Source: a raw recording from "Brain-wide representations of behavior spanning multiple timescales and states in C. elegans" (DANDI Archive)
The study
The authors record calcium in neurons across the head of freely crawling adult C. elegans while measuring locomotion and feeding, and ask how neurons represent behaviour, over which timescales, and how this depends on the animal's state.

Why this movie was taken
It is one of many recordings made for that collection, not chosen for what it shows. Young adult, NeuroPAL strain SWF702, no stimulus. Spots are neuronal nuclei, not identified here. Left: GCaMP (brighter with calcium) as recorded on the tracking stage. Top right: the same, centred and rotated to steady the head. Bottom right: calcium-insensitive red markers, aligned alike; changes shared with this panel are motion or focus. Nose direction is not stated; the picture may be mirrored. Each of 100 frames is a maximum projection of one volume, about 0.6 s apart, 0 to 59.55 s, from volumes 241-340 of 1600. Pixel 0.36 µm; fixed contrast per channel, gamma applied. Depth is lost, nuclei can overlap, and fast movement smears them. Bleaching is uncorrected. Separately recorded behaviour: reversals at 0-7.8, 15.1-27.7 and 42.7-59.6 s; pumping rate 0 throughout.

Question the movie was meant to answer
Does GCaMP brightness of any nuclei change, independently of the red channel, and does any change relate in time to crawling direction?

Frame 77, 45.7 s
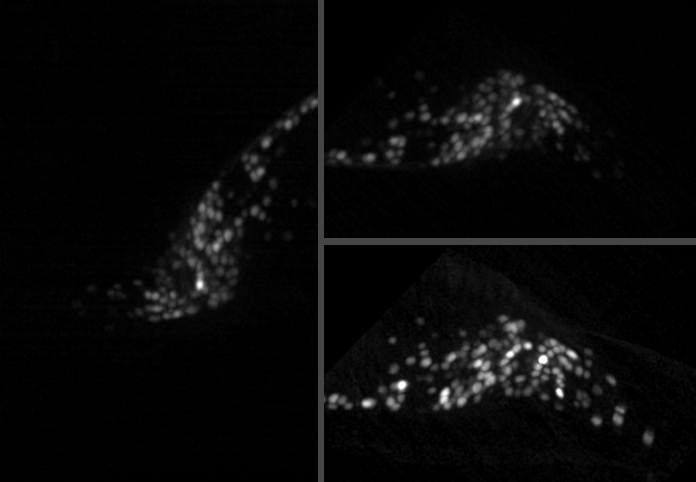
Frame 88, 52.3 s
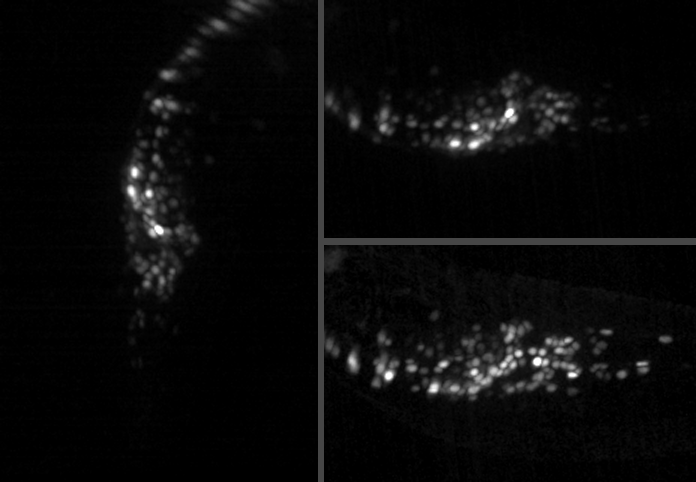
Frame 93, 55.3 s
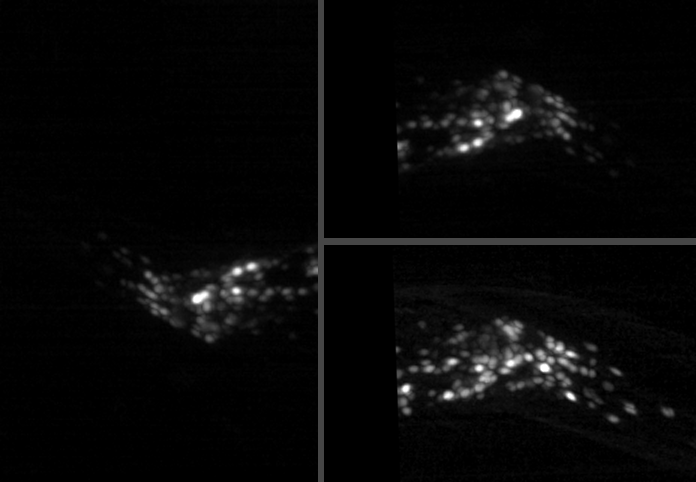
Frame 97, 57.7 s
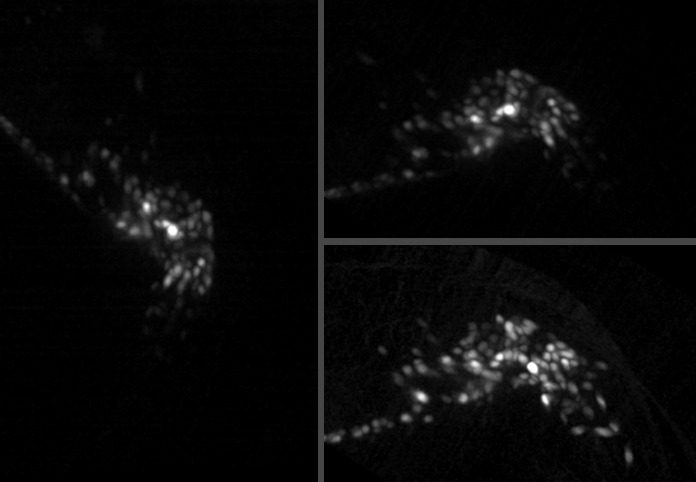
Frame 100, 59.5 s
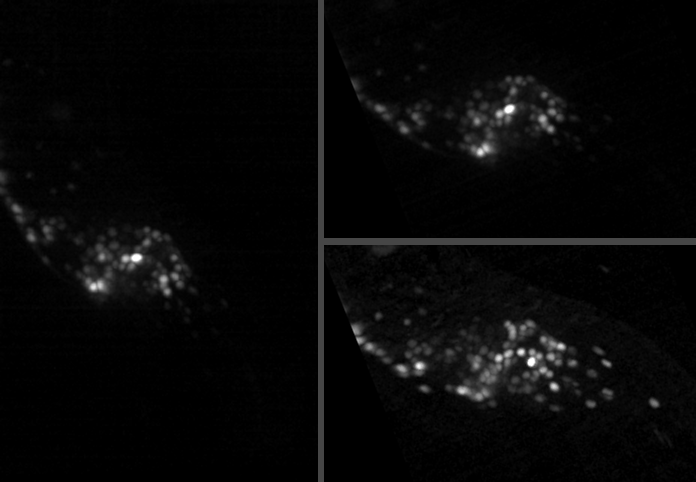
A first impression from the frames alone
Ventral-side nuclei switch on only after a reversal has lasted about 6-10 s, then hold through opposite bends. Frames: these nuclei stay near parity with red early in the third reversal (onset 42.7 s), start rising about 6 s in, and reach about twice red by 52.3 s. They hold that to the end through ventral and dorsal neck curvature. In the second reversal the row climbed from about 1.1 at 21.1 s to nearly 2 by 25.3 s. The red-rich neighbour rises within 2-3 s in the same volumes, so sensor or nuclear delay alone does not explain the lag. Inference: the cells may report elapsed reversal time or an approaching end of reversal, not reversal itself. Only two onsets are visible.

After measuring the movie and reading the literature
Two belly-side nuclei join backing-up seconds late
In one crawling worm, two nerve-cell nuclei on the belly side of the head stayed dim for about 2-6 seconds after each of two observed starts of backward crawling, then brightened over several seconds, stayed bright, and faded slowly after the worm went forward again.

Missing tests first: cell identity, 3D tracking and many reversals are needed for any claim about reversal duration, and none can be run on this clip. Everything below rests on two nuclei, two onsets and one worm.

The observation holds. With the display linearised and nuclei followed by hand-placed, peak-snapped seeds, both nuclei stay low after backing starts and then rise to about 1.9 green/red, while red and a neighbouring marker nucleus stay near-constant. The rise begins about 2-6 s after onset, depending on nucleus and method, and is half complete at 6-7 s in 2 of 2 onsets. A red-rich neighbour starts at about 1 s in the same volumes, so the sensor alone does not explain the wait.

My first submission explained this as an undelayed, smoothed copy of the reversal. A fairer test went against that: a delay at onset followed by slow kinetics fits better on all three traces, and predicts held-out reversals better. The first reader's late switching is therefore better supported than I said. It is not shown to be abrupt: for one nucleus, two-stage smoothing does nearly as well. Slow early crawling and sensor nonlinearity fit worse, though speed was only available as 3 s means.

A timer or an end-of-reversal signal is not supported. One nucleus is flat and the other nearly so while backing continues, and both were already high when the movie began. The strip measure does climb slightly, which counts the other way. The end of the third reversal is outside the clip.

In other worms, 2 of 5 movies show some nuclei joining a long reversal late; 0 of 5 give the same identified cells. In one of them a ventral nucleus responded weakly in a 7 s reversal compared with the same moment of a long one. That fits selective recruitment and argues against a fixed delay.

Could the data handling produce it? Maximum projection can merge overlapping nuclei and hand seeding can pick a neighbour; P1's baseline shows this noise. Neither readily gives a two- to threefold green rise with steady red at both onsets. The 60 s excerpt limits counts, light smoothing is small against the lag, and clipping touches these nuclei only at 52.9-53.5 s.

The source paper could not be opened. The nearest paper I opened describes AVA activity that builds from backing onset and decays slowly; another reports SAAV ramping in reversals. What remains new is the wait before the rise, in cells not yet named.

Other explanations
1. Undelayed leaky copy of the reversal (tau 6-8 s): fits worse on all three traces; also predicts a steeper late slope for P1 than seen (0.026 against 0.005). About 0.1.
2. Multi-stage smoothing (slow circuit plus nuclear GCaMP): near-tie for P2, worse for P1 and strip. About 0.2. Sensor delay alone is unlikely, since N starts at about 1 s in the same volumes.
3. Sensor nonlinearity (leaky, then Hill): BIC worse than delay for P1, P2 and strip by 15, 29 and 47.
4. Slow early backing speed: leaky rectified speed, with or without Hill, fits worse than delay on all three, but speed was available only as 3 s means, so this is a weak test.
5. Timer of elapsed reversal or predictor of its end: not supported, about 0.07. P1 is flat and P2 near-flat while backing continues to the clip end, and P2 is high (1.7-2.2) throughout 0-7.8 s. The slight climb of the strip is the measurement against this dismissal. The third reversal's end is not in the clip.
6. SAAV-like identity: possible, untested, about 0.15. Ventral position and reversal ramping fit; those cells oscillate with head bends, and bend dependence here is inconsistent.
7. Motion, focus, overlap, bleaching: below 0.05 for the rise itself; red and marker are near-constant.

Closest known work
Nearest opened: PMC8439659 (Hallinen 2021, passages): AVA transients begin at backward onset, peak around its end, then slowly decay. Same: slow build-up and decay tied to backing. Differs: identified cell starting at onset; here a 2-6 s wait.
PMC13246447 (Kramer 2026, passages): SAAV ramps in reversals; RIM is high throughout. Same: graded recruitment. Differs: identified cells, oscillation with bends, turn prediction.
PMC7014571 (Kaplan 2020, passages): slow forward/reverse state with nested faster rhythms; no such lag in what I read.
PMC8570696 (Sordillo and Bargmann 2021, passages): RIM active in reversals and controls their length; no late-joining nuclei in what I read.
PMC13277833 (2026 preprint, passages): seconds-to-minutes integrators of aversive stimuli.
PMC10836760 (source): not opened.
Left as new: only the onset wait in unidentified ventral nuclei, two onsets in one worm.

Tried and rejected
Undelayed leaky integrator, favoured in my first submission, now rejected as sole account. Delay applied to both onset and offset with fast kinetics: an unfair rival, replaced. Delay with fast 1 s rise: close for P2, worse for strip. Hill, two-stage and speed-driven models. Central nucleus as fast comparison: rejected for clipping. Matching the pair in three movies failed. Tests not possible here: NeuroPAL identity, 3D tracks, all reversals in 1600 volumes, short reversals of this worm, full-rate velocity.

